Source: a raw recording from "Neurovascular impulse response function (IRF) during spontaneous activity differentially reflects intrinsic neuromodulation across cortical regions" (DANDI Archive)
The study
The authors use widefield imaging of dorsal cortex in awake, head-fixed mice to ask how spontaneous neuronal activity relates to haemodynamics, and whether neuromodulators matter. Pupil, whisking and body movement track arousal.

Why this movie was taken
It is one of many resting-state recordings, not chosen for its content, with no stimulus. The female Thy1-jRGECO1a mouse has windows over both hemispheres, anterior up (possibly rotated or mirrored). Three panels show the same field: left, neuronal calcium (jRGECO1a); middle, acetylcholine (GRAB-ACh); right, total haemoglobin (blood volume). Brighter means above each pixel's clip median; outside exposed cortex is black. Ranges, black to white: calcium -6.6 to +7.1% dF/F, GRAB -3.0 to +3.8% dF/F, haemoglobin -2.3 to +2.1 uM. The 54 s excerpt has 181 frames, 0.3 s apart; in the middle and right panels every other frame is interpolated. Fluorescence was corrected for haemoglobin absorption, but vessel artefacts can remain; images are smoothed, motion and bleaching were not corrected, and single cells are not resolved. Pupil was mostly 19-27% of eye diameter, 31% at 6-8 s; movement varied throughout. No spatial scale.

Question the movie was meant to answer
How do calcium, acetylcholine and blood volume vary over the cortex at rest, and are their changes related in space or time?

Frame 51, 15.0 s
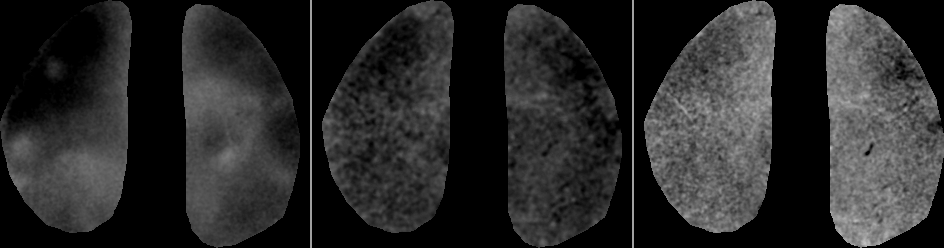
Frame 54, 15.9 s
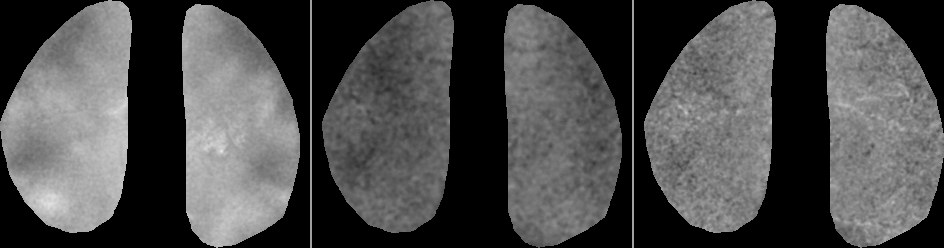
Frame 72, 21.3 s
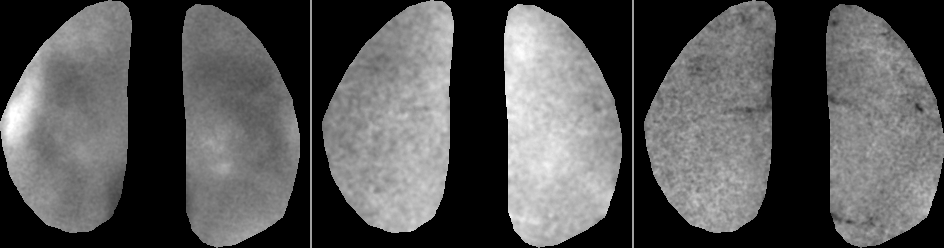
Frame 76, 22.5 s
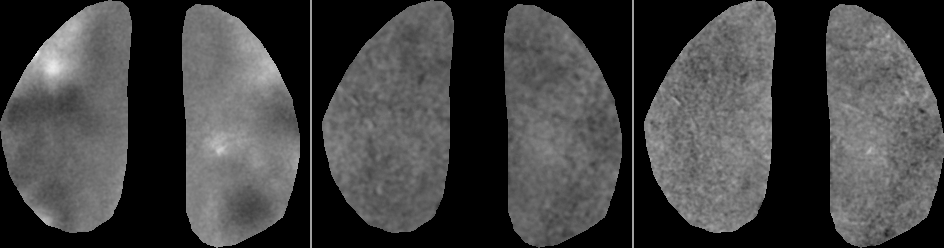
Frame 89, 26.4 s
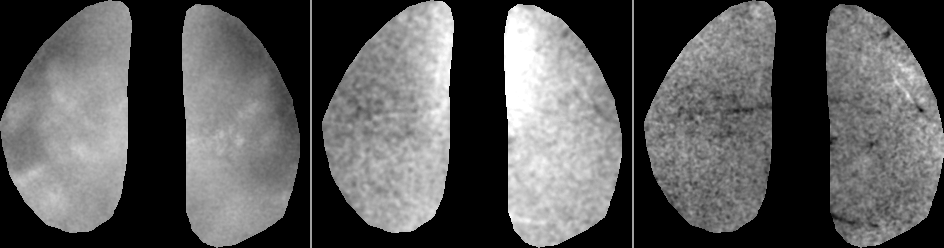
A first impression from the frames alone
GRAB-ACh signal falls faster than such a sensor might be expected to switch off. Seen: acetylcholine is near the top of its range at 21.6 s and about median by 22.2 s; other pulses lose half their size in about 0.6 s. Established, from memory and depending on sensor version: GRAB-ACh off-kinetics measured in cultured cells can be of the order of seconds. Inference: if that applies here, enzyme clearance alone cannot produce these falls. Part of the broad signal may come from motion, changing haemoglobin, illumination or leakage from the calcium channel, or the sensor is faster in vivo, or processing removes slow components. This matters because the summary's main relation, zero-lag calcium-acetylcholine correlation of about 0.7, is what a shared optical component would also create.

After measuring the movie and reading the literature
Fast drops in acetylcholine signal: cause unresolved
In this mouse the green acetylcholine signal can drop across the cortex in about half a second, but one mouse carrying a norepinephrine sensor shows a drop just as steep, so speed alone does not show acetylcholine switching off fast, and small optical disturbances may contribute.

First, what is missing. The mutant sensor, a muscarinic blocker, 10 Hz raw frames and a verified off-time would decide the cause; none was available. What follows shows the falls and narrows their explanation, no more.

The fall at 21.6 s is real: brain-mean GRAB drops from 1.83 to -0.03% in 0.6 s, in both hemispheres and 99.5% of pixels, between two measured frames. It is 1 clean case of the 3 named: at 13.2 s the decline takes 1.2 s while blood volume falls 1 uM, and at 26.4 s it is a 0.9% dip that rebounds. Half-times equal one sampling interval, so no decay constant can be fitted. Taking every sixth frame without averaging could also turn breathing or heartbeat into slower swings, which I could not test; interpolation is excluded. The clip is a 54 s excerpt, and each pixel's median is subtracted, so the zero-ligand level is lost.

Similar relative falls occur in 3 of 5 other movies: 2 of 4 with an ACh sensor and the 1 with a norepinephrine sensor (-1.90% per 0.6 s). Speed by itself is therefore no signature of acetylcholine. Two ACh mice with six to eight times larger signals change slowly, as if calcium were filtered with about 1-3 s decay. In simulation a 2-4 s sensor plus noise of the norepinephrine movie's size reproduces the fall and the autocorrelation. I favour this mixture at about 50%.

Several measurements go against it. A noise-free 1 s sensor fits about as well. The norepinephrine movie's fluctuation is briefer, centred near a vessel, opposite in its relation to haemoglobin and unrelated to movement, whereas GRAB follows movement in 5 of 5 ACh clips. The large-signal mice could hide a small disturbance. Local calcium and haemoglobin coupling, seen in 3 of 3 bilateral ACh movies, predicts only 0.38 of the 1.87% fall, and may itself include true acetylcholine.

Two steps in the reader's argument are not established. A 3 s sensor could fall this fast if its peak stood about 10% above zero-ligand fluorescence. And the zero-lag calcium correlation is as high (0.69, 0.79) in the large-signal mice without local coupling, so optical mixing is not required.

The nearest paper opened, PMC11177117, already reports 3-9% calcium-indicator light in the GRAB channel for this type of preparation and names the same controls; PMC12119086 shows blood-driven changes in low-range GRAB sensors. What remains is a timing illustration of a known caveat, cause untested.

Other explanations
(1) Mostly real ACh falling from a raised tonic level, with an effective off-time near 1 s: 35%. For: fits the simulation, multi-sample pulses, movement correlation (0.45-0.82 in 5 of 5 ACh clips). With the zero at the clip minimum the steepest fall gives 0.84 s; tau of 1, 2 or 3 s needs the peak 4.1, 7.2 or 10.3 % above zero-ligand fluorescence, and that level is unknown. Against: 2 of 4 other ACh movies are slow. (2) Calcium crosstalk alone: 2%; predicted share too small. (3) Blood-correction residue, vessel or brain motion alone: 8%; more important at 13.2-14.4 s, where Hb falls 1 uM; motion was not measured. (4) Processing, or aliasing of heartbeat and breathing by taking every sixth frame, alone: 5%; not testable here. (5) Different sensor version or expression between preparations could explain the amplitude and speed gap and sits under either main account; version is not recorded.

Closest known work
Nearest, opened: PMC11177117. Thy1-jRGECO1a with GRAB-ACh3.0, bilateral window, 10 Hz: jRGECO1a contributes about 3-9% of fluorescence at 470 nm, left uncorrected, expected to rise with low GRAB expression; calcium-ACh correlation judged mainly physiological; EGFP or mutant sensor proposed as control. Same: concern and test. Differs: nothing found on fall rate. Left as new: only a timing illustration of this caveat. PMC12119086, opened: GFP and low-range GRAB sensors show blood-occlusion changes of similar size, widefield GRAB-NE1m resembles GFP, but ACh3.0 at locomotion onset is three times GFP. Differs: event-triggered averages. PMC10272411, opened: iAChSnFR decay to half 10.8 s there, and says GACh2.0 and iAChSnFR fail above 1 Hz because of long decay; other sensors. PMC13251989, PMC10238096 and PMC12075383, opened by keyword: no off-time retrieved. PMC7606762, PMC6093211, PMC9991075, PMC10661869 could not be opened, so the ACh3.0 off-time is unverified.

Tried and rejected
Interpolation as cause: rejected, both ends are real frames. Photon noise: rejected, left-right r 0.94. Calcium plus Hb leakage as sole cause at 21.6 s: rejected, predicts 0.38 of 1.87. Regressing global calcium and Hb leaves a fall of 1.14, but also removes true covarying ACh, and in the same-mouse movie leaves only 0.11 of 2.25; inconclusive. That enzyme clearance cannot produce the fall: not established, zero-ligand level unknown. Zero-lag calcium-ACh correlation: 0.69 here, 0.52 and 0.72 in bilateral ACh, 0.69 and 0.79 in large-signal mice with no local coupling, so a shared optical part is not needed for it. Not done: image registration for motion, tests of seasonal or camera noise, raw-rate fits. The simulation assumes white noise and random bursts; neither was checked.

